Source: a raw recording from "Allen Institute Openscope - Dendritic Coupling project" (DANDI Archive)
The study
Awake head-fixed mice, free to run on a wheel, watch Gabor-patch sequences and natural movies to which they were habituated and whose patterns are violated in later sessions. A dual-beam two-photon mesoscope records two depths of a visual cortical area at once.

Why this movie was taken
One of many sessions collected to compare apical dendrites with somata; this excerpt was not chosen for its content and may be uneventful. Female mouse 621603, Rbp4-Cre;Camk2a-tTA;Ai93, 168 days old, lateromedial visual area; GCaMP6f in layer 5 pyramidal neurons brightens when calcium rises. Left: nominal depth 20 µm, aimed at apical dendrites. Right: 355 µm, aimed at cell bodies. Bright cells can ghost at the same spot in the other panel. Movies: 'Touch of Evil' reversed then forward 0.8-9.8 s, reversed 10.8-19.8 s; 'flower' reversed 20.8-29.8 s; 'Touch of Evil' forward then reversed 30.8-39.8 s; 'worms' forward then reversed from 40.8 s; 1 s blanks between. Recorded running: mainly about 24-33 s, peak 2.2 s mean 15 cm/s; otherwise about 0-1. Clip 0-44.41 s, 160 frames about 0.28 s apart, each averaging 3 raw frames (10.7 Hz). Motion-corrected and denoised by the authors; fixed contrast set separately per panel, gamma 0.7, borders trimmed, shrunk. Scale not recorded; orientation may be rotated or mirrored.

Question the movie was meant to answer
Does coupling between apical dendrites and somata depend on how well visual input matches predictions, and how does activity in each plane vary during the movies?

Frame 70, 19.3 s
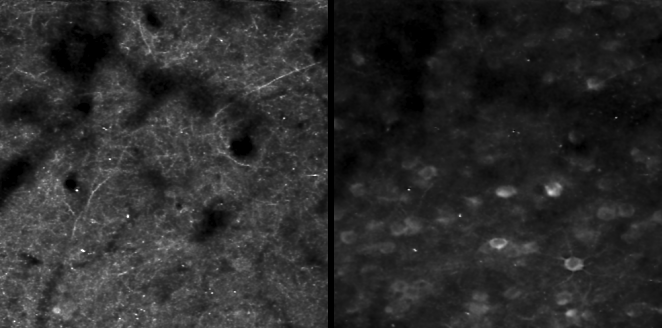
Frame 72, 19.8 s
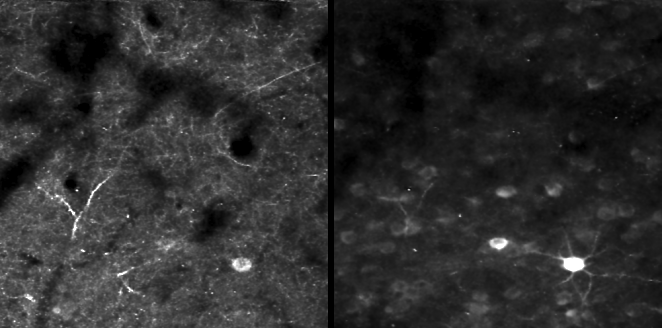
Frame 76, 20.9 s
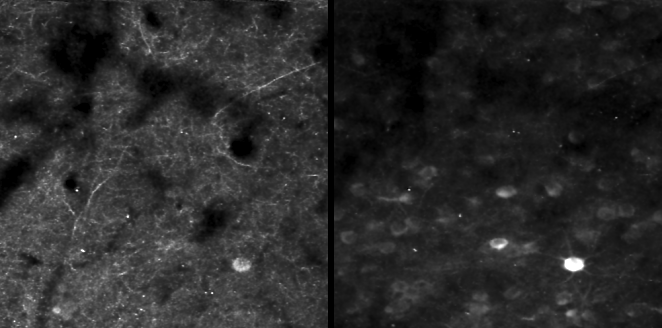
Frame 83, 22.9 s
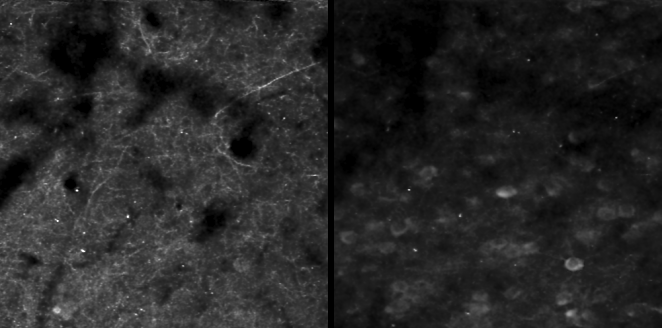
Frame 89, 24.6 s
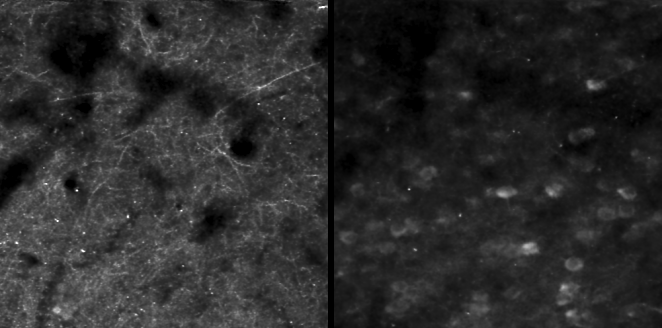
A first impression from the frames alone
The same burster, partner and fork become active near the end of both fully reversed movies. The burster starts to change at about 19.0-19.3 s and again at 28.2-28.5 s. That is roughly 8 s and 7.5 s into the only two complete movies played reversed throughout ('Touch of Evil' 10.8-19.8 s, 'flower' 20.8-29.8 s). Both episodes carry on into the following blank. No comparable burst of this cell or loading of the fork appears near the ends of the two mixed-direction movies (9.8 and 39.8 s). The first episode came with the mouse nearly still and the second during running, so running alone does not explain the recurrence. A late ramp could reflect anticipation of the movie ending, an accumulating mismatch signal or specific late content. Two episodes could also be chance or a slow intrinsic rhythm, and the two movies differ in content.

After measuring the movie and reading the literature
One neuron's two bursts, probably not movie-ending related
In a mouse watching films, one deep cortical neuron and surface branches that may be its own light up twice, each time late in a backward-played film, but three days later the same cell stayed quiet at the end of one backward film and fired once during a normal forward one, so a link to backward film endings is not supported.

The reversed-ending reading needs repetition, and the only same-cell test available came out against it: late bursts in 2 of 2 fully reversed films in this clip, then 0 of 1 three days later. A full-session test with pupil data cannot be run on these excerpts.

The events themselves are real. The deep neuron rises far above noise only twice, from 19.55 s and 28.21 s. The surface fork, branched segment and beads start in the same frames, with little residual motion. The two mixed films end quietly, as the first reader said. Averaging and denoising could shift an onset by a fraction of a second but not create the bursts. The deep soma visible in the surface panel is crosstalk.

The 'partner' is not specific: it also fires at 0-2.5 s and from 43.85 s. Fork, branch and beads behave as one tuft (r = 0.93-0.97). Whose tuft is unproven. Decay-corrected correlation favours neither burster (0.65) nor partner (0.66). Shared onset frames, a fork that is flat during the partner's solo event, and fork-like time courses in patches over the burster's basal dendrites favour the burster. So this is at most one or two cells, not a population effect.

Timing looks striking but was chosen after the fact. Both onsets land late in exactly the two reversed films in 1.7% of circular shifts; their phases differ by 1.35 s, which random pairs match 27% of the time. Against my reading, more deep spots recur late in the reversed pair (9, with 4 exclusive) than in other pairs of this clip, though some are ghosts or parts of the same structures. Background away from active structures also rises at both episodes, including the first, when the mouse was still. This permits, but does not prove, a shared arousal rise; cell onsets are not unusually dense at the first episode.

Three days later the burster is recognisable by its surroundings (patch r = 0.96). At the end of a complete reversed 'Touch of Evil' its maximum is 0.3 MAD above baseline. Its one burst, 27.7 MAD, begins 6.1 s into the forward film, while four neighbouring cells hardly change. Reversal is therefore not necessary for it to fire, and a reversed ending is not sufficient.

One silent repeat does not exclude a response that adapts or varies, since movie responses change gain across weeks (PMC8397750). Coincident soma and tuft events, more frequent with running, are established in layer 5 (PMC6974354). What remains as new is only an unreplicated coincidence of timing. Conclusion: events confirmed, biology ordinary, reversed-ending signal not supported, cause of the timing untested.

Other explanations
1. Late-movie anticipation or accumulating mismatch in reversed films, about 4%. For: 2 of 2 here. Against: 0 of 1 in the same-cell repeat, a burst in forward playback, phase jitter.
2. Late movie content, about 8%. For: another cell (357,191) peaks about 1 s into both 'Touch of Evil' films that begin reversed, though also at other times. Against: the two bursts come in different films; reversed 'Touch of Evil' did not evoke one later.
3. Running or arousal alone, about 10%. For: episode 2 falls in the run, and the quiet background rises at both. Against: no recorded running at episode 1; many other background peaks (26.8, 32.4 s) bring no new burst. No pupil data.
4. Slow rhythm of about 8.7 s, about 3%. Against: no burst near 10.9 or 36.9 s.
5. Artefact, about 3%. Crosstalk explains the soma in the left panel and the faint fork in the right. Motion is negligible. Denoising or 3-frame averaging could blur or align onsets by under about 0.3 s, but could not make two bursts 8.7 s apart.

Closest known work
NEAREST: PMC6974354 (opened at passages): layer 5 soma, trunk and tuft imaging in awake mouse V1. Same: tuft-wide events coincide with somatic events, some somatic events fail to reach the tuft, running raises activity without changing coupling. Differs: V1, gratings or darkness. Left as new here: nothing that the counts support; only an unreplicated timing coincidence in LM with reversed films.
PMC8397750 (opened at passages): V1 L2/3 responses to repeated natural movies are sparse episodes, precise in time but unstable in gain across weeks. Differs: L2/3, no reversal.
PMC13496207 (opened at passages): ramps during passive stimulation reflect relaxation from stimulus-evoked activity, not anticipation. Differs: brief audiovisual stimuli, L2/3 excitatory, VIP and SST neurons.
PMC10860604 (abstract only): pattern-violation responses in somata and distal dendrites over days. Differs: the abstract does not mention reversed films.
PMC10849505 (abstract only): activity rises when an expected stimulus is omitted. Differs: trained sequences, V1 L2/3.

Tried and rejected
- Cells late in both of any two movies: the reversed pair gives 9 deep spots, 4 exclusive, against 0 exclusive for the other five pairs in this clip. This goes against my reading, but deep spots include fork ghosts and are not independent cells. A reversed/mixed pair in rec_15985420 gives 16 and 3.
- Windows 8.66 s apart: the observed pair gives the maximum both-active count (8 deep, 41 surface spots), also against my reading, with the same dependence and after-the-fact choice.
- Same-content correlations between segments were near zero (-0.11 to 0.07): no power to settle content tuning.
- Decay-corrected correlation did not separate burster from partner as the fork's owner. A third deep cell (594,87) also follows the fork moderately (0.45).
- The normalised population trace in a check dips when bright cells fire (background subtraction), so it is only a weak check.
- The partner match in rec_15983762 was insecure (r = 0.77) and not used.

